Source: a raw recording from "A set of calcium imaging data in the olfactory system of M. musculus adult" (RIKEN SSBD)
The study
The collection uses in vivo two-photon GCaMP imaging in adult mice to record sensory neuron cell bodies, their axon terminals in olfactory bulb glomeruli, and mitral/tufted cell dendrites and cell bodies. It compares activity during nasal airflow and during odors at several dilutions.

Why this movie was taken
It is trial 1 at airflow rate 200 (probably mL/min) in field posterior2, one of several repeats and rates (50, 100, 200, 300). It shows mitral/tufted cell dendrites in glomeruli; the GCaMP variant is not recorded. Both panels show the same 509 x 509 µm field. Left: fluorescence in gray, fixed contrast, lightly smoothed. Right: dF/F against the mean of 0-9 s, blurred by 4 µm: black no change, red +30%, yellow +80%, white +150% or more, blue -25%, cyan -50%. There are 104 frames, 0.429 s apart, each a 3-frame running mean, from 0.0 to 44.2 s. Stimulus times are not recorded; onset near 13 s is only inferred from sampled trials of the series, and offset is not given. Motion and bleaching are uncorrected, detector offset is not subtracted, and sniffs cannot be resolved; fast flicker or banding may be aliasing.

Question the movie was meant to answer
Does the dendritic calcium signal change during nasal airflow at this rate and, if so, where, when and in which direction?

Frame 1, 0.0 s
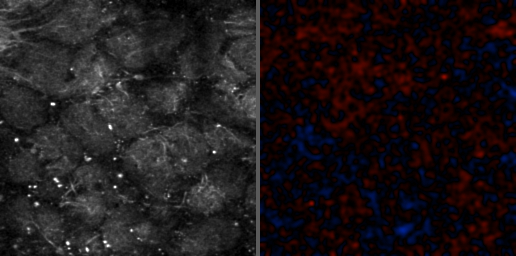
Mitral and tufted cells, the output neurons of the olfactory bulb, each send an apical dendrite into a glomerulus, where it branches into a tuft and receives glutamate from sensory axons that, as known from other work, share one odorant receptor. Resting GCaMP fluorescence shows these tufts as rounded, packed territories roughly 50-100 µm across, with fine dendritic branches resolved inside several and running between some. The dim gaps probably hold unlabelled periglomerular interneurons, glia and vessels; the compact bright specks could be autofluorescent granules or cut-across processes.

Calcium enters the tufts through glutamate receptors and voltage-gated channels, so GCaMP reports synaptic drive and spiking, while local interneurons can suppress both. Nasal airflow tests this circuit without an added odor: in other work, many sensory neurons also respond to mechanical pressure, and airflow could carry ambient odor too. Tufts could therefore gain or lose calcium, depending on the balance of excitation and inhibition.

At present the tufts are at rest, before the inferred onset. The dF/F signal is a fine, low-amplitude mottle on both sides of baseline, and no glomerulus stands out as a whole. The few broader weak patches could be spontaneous or breathing-linked activity, slow drift or noise.

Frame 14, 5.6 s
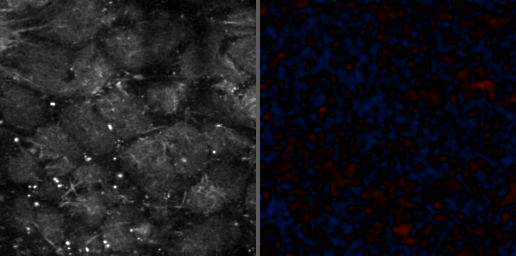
Before the inferred airflow onset, single glomeruli are spontaneously active, each on its own schedule. One tuft in the lower right corner is weakly above baseline at 0.9 s. Another, on the left of the field, stays slightly low until 2.6 s, rises across its whole territory, roughly 80 µm wide, at 3.9 s, and has faded by 5.6 s. A tuft near the bottom follows at 4.7 s and is also back by 5.6 s. The matching glomerular outlines and staggered timing argue against tissue motion or noise.

Mitral and tufted cells of one glomerulus share sensory input and are electrically coupled, as known from other work, so a brief burst could probably fill a whole tuft with calcium. Breathing-driven input is another possible source.

A small tuft at the bottom goes from below to above baseline. Its early low, already a distinct patch at 0.0 s, may not be inhibition, because later activity raises its 0-9 s mean. Any airflow response must outlast or exceed these transients.

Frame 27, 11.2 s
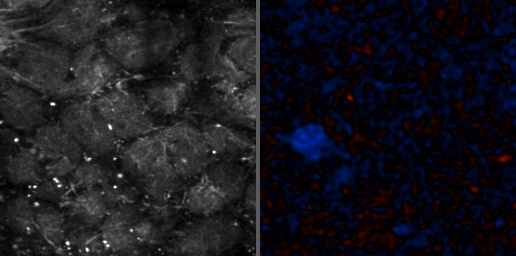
Before the inferred onset, one left-hand glomerulus loses calcium across its whole tuft, probably the same tuft that rose at 3.9 s. It is weakly low at 6.4 s, near baseline at 7.3-9.4 s, low again at 10.3 s and clearly lower by 11.2 s, when its resting fluorescence also looks dimmer. It now lies below its own 5.6 s level, so the earlier burst in the baseline cannot explain the drop. Its neighbours stay sharp, arguing against tissue motion. Mitral and tufted cells here probably fire less, through periglomerular inhibition or a lull in sensory drive; calcium alone cannot separate these. An earlier airflow onset is possible.

The small bottom tuft stays active, peaks near 7.3 s and is below baseline by 10.3 s, so its early low probably reflected a quiet phase. An adjoining tuft rises weakly at 9.4-10.3 s, and a patch at the right edge flares at 8.6 s, shrinking to a small spot. Such staggered timing suggests local, ongoing activity, with no field-wide response yet.

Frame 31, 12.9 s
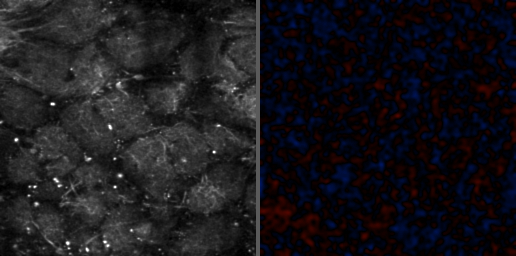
The left-hand glomerulus regains its calcium: its tuft is still clearly low at 11.6 s, weakens across its whole territory at 12.0-12.4 s and is back near baseline by 12.9 s, with its resting fluorescence brighter again. A dip of about 2 s that reverses this fully is not bleaching or lasting drift. Its mitral and tufted cells probably paused and then resumed firing, as inhibition lifted or sensory drive returned. The recovery also weakens the idea that the drop began a sustained airflow suppression.

Other tufts keep their own schedules. The tuft with coarse, tangled dendrites at lower right rises weakly, peaks at 12.0 s and fades by 12.9 s. The small bottom tuft leaves its low phase by 12.9 s, while a territory below the recovered tuft stays slightly low.

Tufts in the lower left corner rise from 12.0 s and stay weakly raised. This could be an early airflow response, but it remains within the range of spontaneous activity, and most of the field is unchanged.

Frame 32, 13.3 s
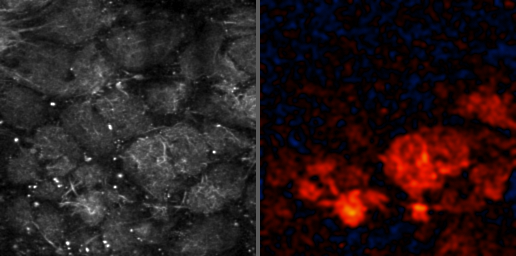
Many glomeruli in the lower half and along the right side of the field gain calcium together, within one frame step, the first coordinated response and close to the inferred airflow onset. The two halves of a large tuft with coarse dendrites, possibly adjoining glomeruli, rise by about 25% and 15%, and a smaller tuft at lower left, with straight dendrites radiating from it, rises most, by about 40%. A compact patch below the large pair rises nearly as much, and tufts farther right and others at lower left join them. In the strongest tufts individual dendrites also brighten in resting fluorescence and neighbours stay sharp, so this is not motion.

Mitral and tufted cells are probably receiving a synchronous volley from sensory axons, driven by airflow pressure or ambient odor carried in it; frame averaging hides their firing order. The upper glomeruli remain near baseline. They could have weaker drive, or, because image lines are collected in sequence, they may have been recorded just before the airflow took hold.

The lower-left-corner tufts, weakly raised since 12.0 s, edge up rather than fade as the others switch on, so their early rise cannot yet be called either spontaneous or an early response.

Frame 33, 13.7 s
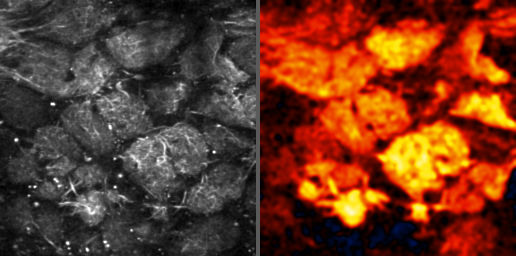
Airflow-timed excitation now spreads to most glomeruli in the field, and the tufts already active climb further. The large adjoining pair with coarse dendrites reaches roughly 65-85%, the lower-left tuft with radiating dendrites about 100%, and individual dendrites brighten in raw fluorescence. The upper glomeruli jump from baseline to about 40-80%, so they are driven too. Their lag is probably not neural: the response is progressively less advanced toward the upper field whichever glomerulus is sampled, as expected if lines are scanned from top to bottom and the onset fell mid-frame, while frame averaging softens the rise.

The signal fills whole tufts and stops at glomerular borders, as expected if sensory axons drive each group of mitral and tufted cells, with electrical coupling probably spreading the depolarization. Drive remains uneven: a dim tuft at the left edge stays near baseline, and territory along the bottom is slightly low. That low could be interneuron inhibition, or a baseline raised by the small bottom tuft's earlier activity.

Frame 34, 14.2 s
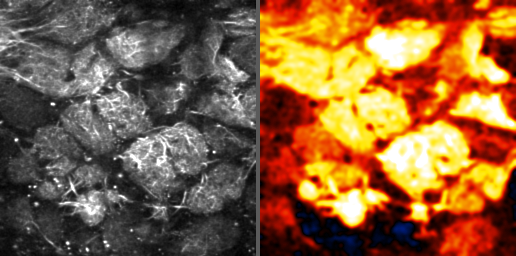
Mitral and tufted cells are still being driven hard, and calcium keeps building in almost every tuft that had switched on. The large adjoining pair, the broad upper glomerulus, the right-edge tuft and the lower-left tuft with radiating dendrites reach about 120-150% or more, while the upper-left group roughly doubles to 80-100%. The upper glomeruli have nearly caught up, so their late start did not mean weak drive. Continued input and firing probably sustain the climb, although slow indicator kinetics and frame averaging stretch it.

Response strength still differs between neighbours: the dim left-edge tuft barely rises, the bottom-right tuft stays near 30-40%, and one half of the broad upper territory exceeds the other, perhaps because two glomeruli adjoin there. Weak gains in the gaps could be passing dendrites or out-of-focus light.

The low territory along the bottom persists and extends leftward as its neighbours rise. This mildly favours interneuron inhibition over a raised baseline alone, but the drop is small.

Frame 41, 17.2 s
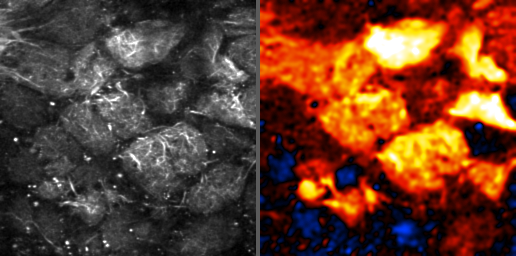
The airflow response peaks at about 14.6 s, then splits: some glomeruli keep their calcium, others lose most of it, and a few fall below rest. Nearly all active tufts have fallen by 15.4 s and drop further by 16.3 s, after which the decline slows. The broad upper glomerulus and right-edge tuft remain near 150% in places, and the coarse-dendrite pair near 70-75%, but the upper-left group falls to about 40-50% and the compact patch below the pair returns almost to baseline. Such unequal decay argues against bleaching. Sensory adaptation and feedback inhibition onto axon terminals or tufts probably curb the drive, more strongly in some glomeruli; airflow might also have weakened or ended, leaving different decay rates.

The small tuft above the radiating dendrites reverses from about 70-75% to just below baseline by 16.3 s and about -12% by 17.2 s. Two tufts with no initial excitation also drop while their neighbours are driven: the small bottom tuft to about -20% and a lower-left tuft to about -10%. All three pass below their lowest levels before onset, so earlier activity in the baseline cannot explain the drops. Interneuron inhibition recruited by the active glomeruli fits best, though loss of tonic drive remains possible.

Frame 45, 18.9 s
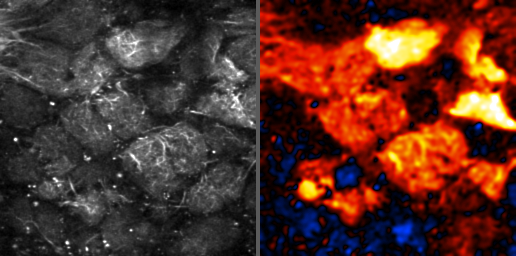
Mitral and tufted cells keep losing calcium gradually after the airflow peak, and glomeruli diverge further. The right-edge tuft changes little, staying near 150% in places, where the display saturates. The broad upper glomerulus holds until about 18.5 s, then slips clearly by 18.9 s. The coarse-dendrite pair falls steadily to roughly 40-50%, its upper-left neighbour to about 35%, and the upper-left group to about 30-40%. The round tuft between the coarse-dendrite pair and the right-edge tuft returns from weak excitation nearly to baseline.

In the right-edge tuft, a high signal more than 4 s after the peak probably outlasts indicator decay, so sensory axons are likely still driving it. That favours continued airflow with glomerulus-specific adaptation or inhibition, although persistent firing after offset remains possible.

The small tuft above the radiating dendrites, the small bottom tuft and the lower-left tuft stay suppressed, at about -15%, -20% and -10%. The deepest lows keep glomerular outlines and hold steady while quiet tufts elsewhere stay near baseline, so interneuron inhibition or reduced tonic drive explains them better than bleaching or drift.

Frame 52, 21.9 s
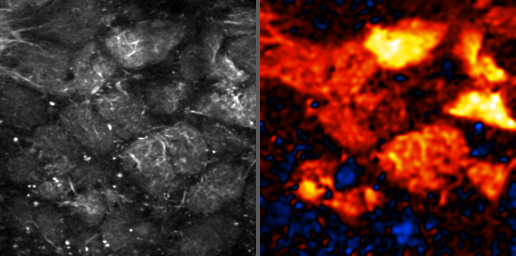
Several glomeruli are still being driven about 7 s after the peak, while others drop out. The broad upper tuft dips to about 110% at 19.7 s and regains about 135% at 21.0 s, the tuft with coarse, bright dendrites goes from about 35% to 50%, and most other driven tufts gain a little with them, before several slip again by 21.9 s. Passive indicator decay cannot rise again, so their mitral and tufted cells probably still receive input; this supports continued airflow, and the shared timing suggests a brief change in the common sensory drive, which breathing or aliased sampling could also produce. The right-edge tuft stays near 100%.

The large tuft on the upper-left side of the coarse-dendrite pair looks like two glomeruli: from 21.5 s the half nearer the round tuft falls to about 15% and its dendrites dim in raw fluorescence, while the other half keeps about 25-30%. Adaptation or local inhibition probably acts more strongly on one input channel.

The bottom-right tuft loses its weak gain by about 21 s. The small low tuft and the small bottom tuft stay suppressed.

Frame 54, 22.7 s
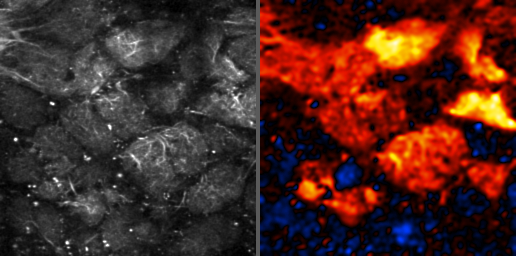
Mitral and tufted cells in the two glomeruli on the upper-left side of the coarse-dendrite pair converge, each changing slightly in its own direction. The half nearer the round tuft, at about 15% at 21.9 s, gains a few percent by 22.7 s, most clearly along its upper dendrites, while the other half slips from about 28% to 22%. Opposite changes in touching tufts suggest two separate input channels and argue against bleaching, but both are close to the noise. A brief lull in sensory drive or passing interneuron inhibition could produce them, and breathing could contribute.

At lower left, the compact tuft beside the radiating dendrites falls from about 70% to 60%, and the weakly active territory above it fades, probably as adaptation continues. The broad upper tuft dips slightly. The right-edge tuft eases but stays strongly active, and the small low tuft and small bottom tuft remain suppressed, so there is no field-wide collapse to mark airflow offset.

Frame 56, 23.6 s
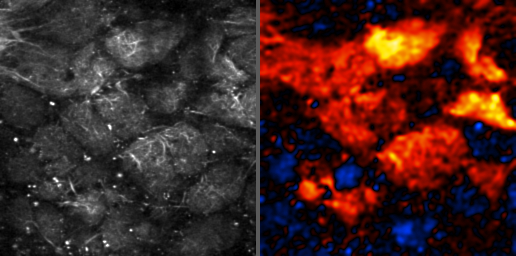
Mitral and tufted cells in many glomeruli lose calcium together in a small step, mostly after 23.2 s. The right-edge tuft, the most persistent so far, slips from about 80% to 65% on average. The large tuft with coarse dendrites, its weakly active lower-right neighbour and the lower-left tufts also weaken.

Low areas consolidate at the same time: a left-hand territory forms a patch of about -10%, and the low patch around the small bottom tuft widens towards glomerular size. The small low tuft barely changes.

A shared loss of sensory drive probably explains the synchrony better than separate adaptation in each glomerulus, and frame averaging would blur an abrupt end into a first small step like this. The upper glomeruli, including the broad one, change less, like their lag at onset; if top-to-bottom scanning caused that lag, a mid-frame airflow offset could look like this. A breathing-linked dip remains possible, and a continued fall reaching the upper tufts would favour offset.

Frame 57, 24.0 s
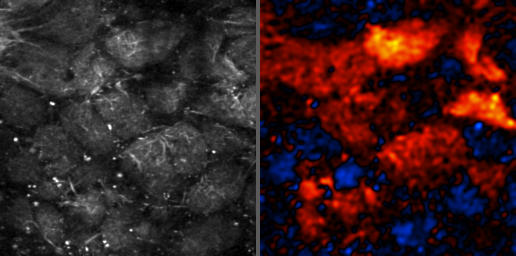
Mitral and tufted cells across the field lose calcium together, and the fall now reaches the upper glomeruli, the result I said would favour airflow offset. The broad upper tuft drops from about 65% to 45% on average, the upper-left group weakens throughout, and the right-edge and coarse-dendrite tufts keep falling. Sensory drive has probably stopped or dropped sharply near 23.5-24 s, about 10 s after the response began, with indicator decay and frame averaging stretching the decline; a breathing-linked lull would soon reverse.

The lower-right tuft with tangled dendrites goes to about 10% below baseline, and a left-hand territory beside the large pair also turns slightly low. Lingering interneuron inhibition could be exposed as excitation fades; the tangled-dendrite tuft is now lower than at any time before onset, so its earlier activity cannot account for the drop.

The lower-left tuft that airflow had held about 10% below baseline does the opposite, rising past baseline to nearly 20% and brightening in raw fluorescence, so this is not field-wide dimming. Its sign change as its neighbours lose drive fits release from inhibition, although spontaneous firing could explain it.

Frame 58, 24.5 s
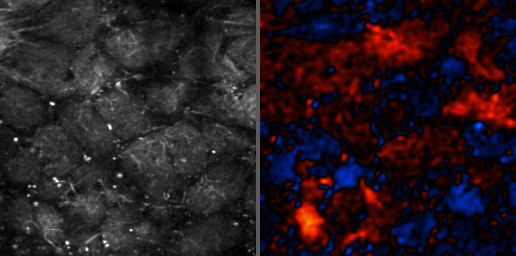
Mitral and tufted cells lose calcium quickly in nearly all the airflow-driven glomeruli. The broad upper tuft falls from about 45% to 15%, the right-edge tuft to about 20%, and the coarse-dendrite pair and upper-left group keep only weak signal. A fall by more than half within one frame step, with no rebound, strengthens the case that sensory drive has stopped. The earlier decline was much slower, as adaptation would predict, and this pace probably reflects mainly calcium clearance and indicator decay, slowed further by frame averaging.

The round tuft between the large pair and the right-edge tuft is at or slightly below baseline. The small low tuft and the tangled-dendrite tuft stay low, at about -18% and -13%, so inhibition or reduced tonic drive may outlast the excitation. The small bottom tuft, held near -20% through the airflow response, instead begins to recover.

The lower-left tuft that had begun to rise climbs further, to about 45%, with brighter raw fluorescence, while its neighbours fade. An off-response, probably through release from interneuron inhibition, fits both this timing and its earlier suppression. In three other trials at this airflow rate the same tuft reaches nearly the same level at the same moment, which makes a chance spontaneous burst unlikely.

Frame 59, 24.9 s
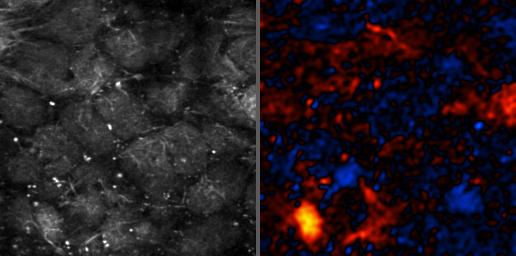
Mitral and tufted cells in most airflow-driven glomeruli finish losing their calcium, while several quiet or suppressed glomeruli become active. The broad upper tuft falls from about 15% to a faint remnant, clearest along a dendrite-like strand at its border, and the coarse-dendrite pair is almost at baseline. With no general rebound, this fits ended sensory drive and calcium clearance better than a breathing lull.

The lower-left tuft climbs from about 45% to 70%, filling its territory and brightening in raw fluorescence. Such a steady rise over about 1 s as its neighbours fade requires fresh calcium entry, most likely an off-response through release from inhibition. Territory around the bottom tuft with straight dendrites also gains weakly.

A second glomerulus, cut by the field's right edge, joins them. It lay near baseline through most of the response while the larger right-edge tuft beside it was strongly driven, and it now rises from about 8% to 30% as that neighbour fades, so it is a newly active tuft, not a remnant. The small low tuft and tangled-dendrite tuft stay well below baseline, consistent with inhibition or reduced tonic drive outlasting excitation.

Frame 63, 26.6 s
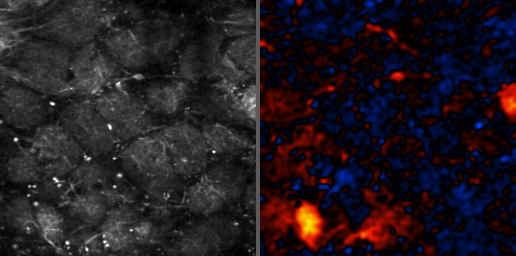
With airflow drive apparently over, the tufts settle individually and the late responders peak. Remaining excitation in the upper glomeruli fades, while the small low tuft and tangled-dendrite tuft recover gradually towards baseline, as expected if inhibition is lifting or tonic drive returning. The small bottom tuft crosses from low to about 10% above baseline, and the left-hand territory also becomes weakly active, so their dips were not bleaching.

The lower-left tuft reaches about 80-85% at 25.3-25.7 s and eases to about 65-70%, so its mitral and tufted cells keep firing for at least a second after their neighbours stop. The edge tuft on the right peaks near 60% at 25.7 s, then eases, and activity around the bottom tuft with straight dendrites fills more of its territory. Their shared timing after the fall, repeated in three other trials at this rate, identifies off-responses; release from inhibition or rebound firing are candidate causes.

From 25.3-25.7 s, a compact swelling with thin processes on both sides brightens between glomeruli. It may be an external tufted cell body or a dendrite becoming active. It was slightly below baseline just before, and it brightens at the same delay in the repeats, so calcium entry explains it better than a chance focal shift.

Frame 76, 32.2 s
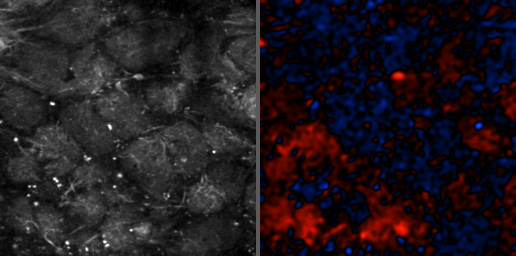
The glomeruli stay out of step after the airflow response, with a slow, local handover of activity in the lower left and no new field-wide drive. The strongly active lower-left tuft falls from about 65% to 25% by 30.5 s, far slower than the post-airflow collapse, so its mitral and tufted cells are probably tapering their firing. Its corner neighbour and the bottom tuft with straight dendrites instead strengthen to about 20% and 30% until about 29.2 s, then ease, and the small bottom tuft, suppressed during airflow, holds near 25%. A left-hand tuft rises gradually until 31.3 s, and another toward the right edge also gains weakly. The corner, bottom and left-hand tufts rise after the collapse in three other trials at this rate as well, so these late, staggered gains look more like slow network rebound than returning spontaneous activity.

The edge tuft's off-response fades, while the small low tuft and tangled-dendrite tuft reach baseline by about 29-30 s, consistent with inhibition lifting.

The compact swelling stays bright as its processes fade. Paired gains and losses beside bright granules reveal a tissue shift of about 1 µm, but it was already present during the airflow response, before the swelling brightened, so shift alone cannot explain the swelling's rise.

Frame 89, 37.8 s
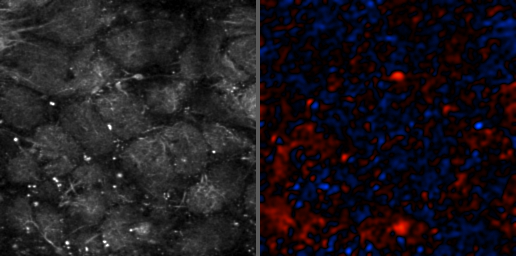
Single glomeruli are again active briefly and locally, with no new field-wide drive. The left-hand tuft fades by 33.9 s, regains roughly 15-20% across its territory at 35.2 s and falls back to a weak remnant by 36.0 s. The tangled-dendrite tuft at lower right, nearly silent at 33.9 s, rises by about 10% around 35.2-36.0 s and is back near baseline by 36.9 s. Its mitral and tufted cells were suppressed after airflow, so this small burst, a little larger than those before onset, suggests that inhibition has largely lifted or tonic drive has returned. Both tufts are active at 35.2 s, as is weakly a territory near the upper right, so a shared breathing-linked input is possible.

The lower-left corner tufts keep easing, probably as firing tapers. The bottom tuft with straight dendrites stays active until about 35.2 s, then fades, leaving a compact spot that matches the small bottom tuft. This tuft, held low during airflow, keeps about 22-25% above baseline, a lasting gain that fits a slow rebound better than tissue shift, because the shift beside the granules was already present while the tuft was suppressed. The compact swelling also persists.

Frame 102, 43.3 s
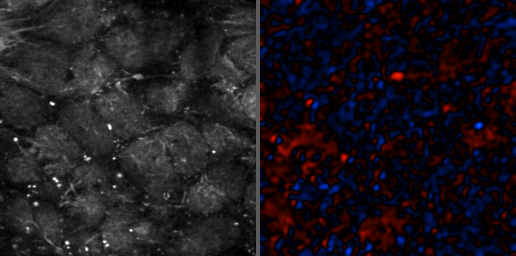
Single glomeruli again run on their own schedules, with no new field-wide drive. The left-hand tuft shows two separate bursts: calcium reaches roughly 20-25% at 39.1 s, is almost gone by 40.3 s, returns to about 15-20% at 41.6 s and has largely faded by 43.3 s. In the second burst its upper part is strongest first, and the lower part gains by 42.5 s, perhaps because separate dendrites or a second glomerulus contribute. The tangled-dendrite tuft rises weakly with the first burst but not the second, while a tuft at the upper right edge joins only the second. This inconsistent pairing weakens shared breathing input and favours local spontaneous activity.

The small bottom tuft, raised since about 28 s, falls from about 20% to baseline by 41 s while the granule pairs persist, so its gain was calcium activity and not tissue shift. The tuft with straight dendrites beside it is weakly active again by 43.3 s. The lower-left corner eases further, and the large airflow-driven tufts remain near baseline, so the response reversed almost fully.

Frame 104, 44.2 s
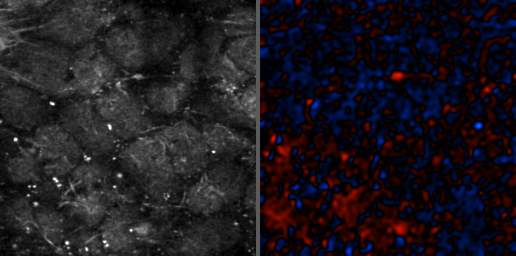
Local spontaneous activity continues, moving from one glomerulus to another without a new field-wide drive. The left-hand tuft loses most of its calcium by 43.8 s, leaving a remnant at its outer edge by 44.2 s, as its second burst ends. The lower-left tuft with radiating dendrites instead rises from 43.8 s to about 10%, and the corner tuft strengthens slightly, so its activity is not simply tapering off. The small bottom tuft becomes active again, at roughly 15-20%, while the granule pairs stay constant, which further favours local calcium activity over tissue shift. The tangled-dendrite tuft slips weakly below baseline, perhaps through a lull in input or brief inhibition, though the change is close to noise.

Across the recording, the mitral and tufted cells answer airflow mainly with excitation: a synchronous rise near 13.3 s in most glomeruli, uneven adaptation, then collapse near 24 s. A few tufts do the reverse, held 10-20% below baseline while the rest are driven and becoming active once drive ends. This pattern recurs in three other trials at this rate, so it belongs to the airflow response; local inhibition is the likely cause, but calcium alone cannot prove it.

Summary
Mitral and tufted cells collect sensory input through dendritic tufts in glomeruli, and GCaMP reports the calcium that enters with synaptic drive and firing. Local interneurons, known from other work, can curb both. Before about 13 s, single glomeruli rose and fell on separate schedules, including a left-hand tuft that dipped near 11 s and recovered by 12.9 s. At 13.3 s many tufts switched on together; most had joined by 13.7 s, and the strongest reached about 120-150% or more near 14.6 s. Calcium then declined unevenly: the broad upper and right-edge tufts stayed high, others fell to baseline, and three went below it: a small tuft above the radiating dendrites, a small bottom tuft and a lower-left tuft, probably through adaptation and inhibition. From 23.6 to 24.9 s nearly all driven tufts lost their calcium, as expected if sensory drive ended about 10 s after it began. The suppressed lower-left tuft then rose to about 85%, and a tuft at the right edge to about 60%. The other low tufts recovered by about 30 s, and local, staggered activity continued to 44.2 s.

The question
Yes: dendritic calcium changed strongly, mainly upward, in most glomeruli. The increase began at 13.3 s, was widespread by 13.7 s, remained in a subset at 22.7 s and was almost gone by 24.9 s. Whole tufts responded within glomerular borders and the driven tufts returned near baseline, so motion or bleaching cannot explain it; the tissue moved only about 1 µm. Decreases were smaller and local: the small bottom tuft (about -20%), the tuft above the radiating dendrites (-12 to -19%), the lower-left tuft (about -10%) and, after the collapse, the tangled-dendrite tuft (about -13%). Each fell below its lowest level before onset. Three other trials at this rate show the same onset, collapse and low tufts, which ties the changes to the stimulus. Stimulus times remain inferred, however, and pressure cannot be separated from ambient odor. Other work finds airflow responses in about half of glomeruli in sensory axons, with a broader spread in mitral cells (reviewed in PMC13116878).

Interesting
1. Some tufts answer airflow in reverse. The lower-left tuft sits about 10% below baseline while its neighbours are driven, then rises from 24.0 s to about 85% at 25.3-25.7 s; the small bottom tuft goes from -20% to about +25% by 28 s. The right-edge tuft, only briefly and weakly excited, joins the off-response, as does a compact swelling that may be a cell body. The off-responses recur in three repeats, so their link to the end of drive is well supported. Release from inhibition or rebound firing could cause them. Varying airflow duration and blocking local GABA receptors would test it.

2. The small tuft above the radiating dendrites switches from about 70-75% to -12% by 17.2 s, reaches about -19% near 24.5 s and recovers by about 30 s. Delayed inhibition could outlast its excitation. The reversal is clear and repeats, the mechanism uncertain. Imaging axon terminals and dendrites together, with local GABA receptor block, could separate inhibition from lost sensory drive.

3. Neighbouring glomeruli keep their calcium very differently, and one of two touching tufts lost its signal earlier than the other near 21.5 s. Input channels may adapt separately. The unequal persistence is well supported, the small opposite change at 21.9-22.7 s is close to noise. Repeats with recorded breathing and axon-terminal imaging would show whether the differences arise before the mitral and tufted cells.

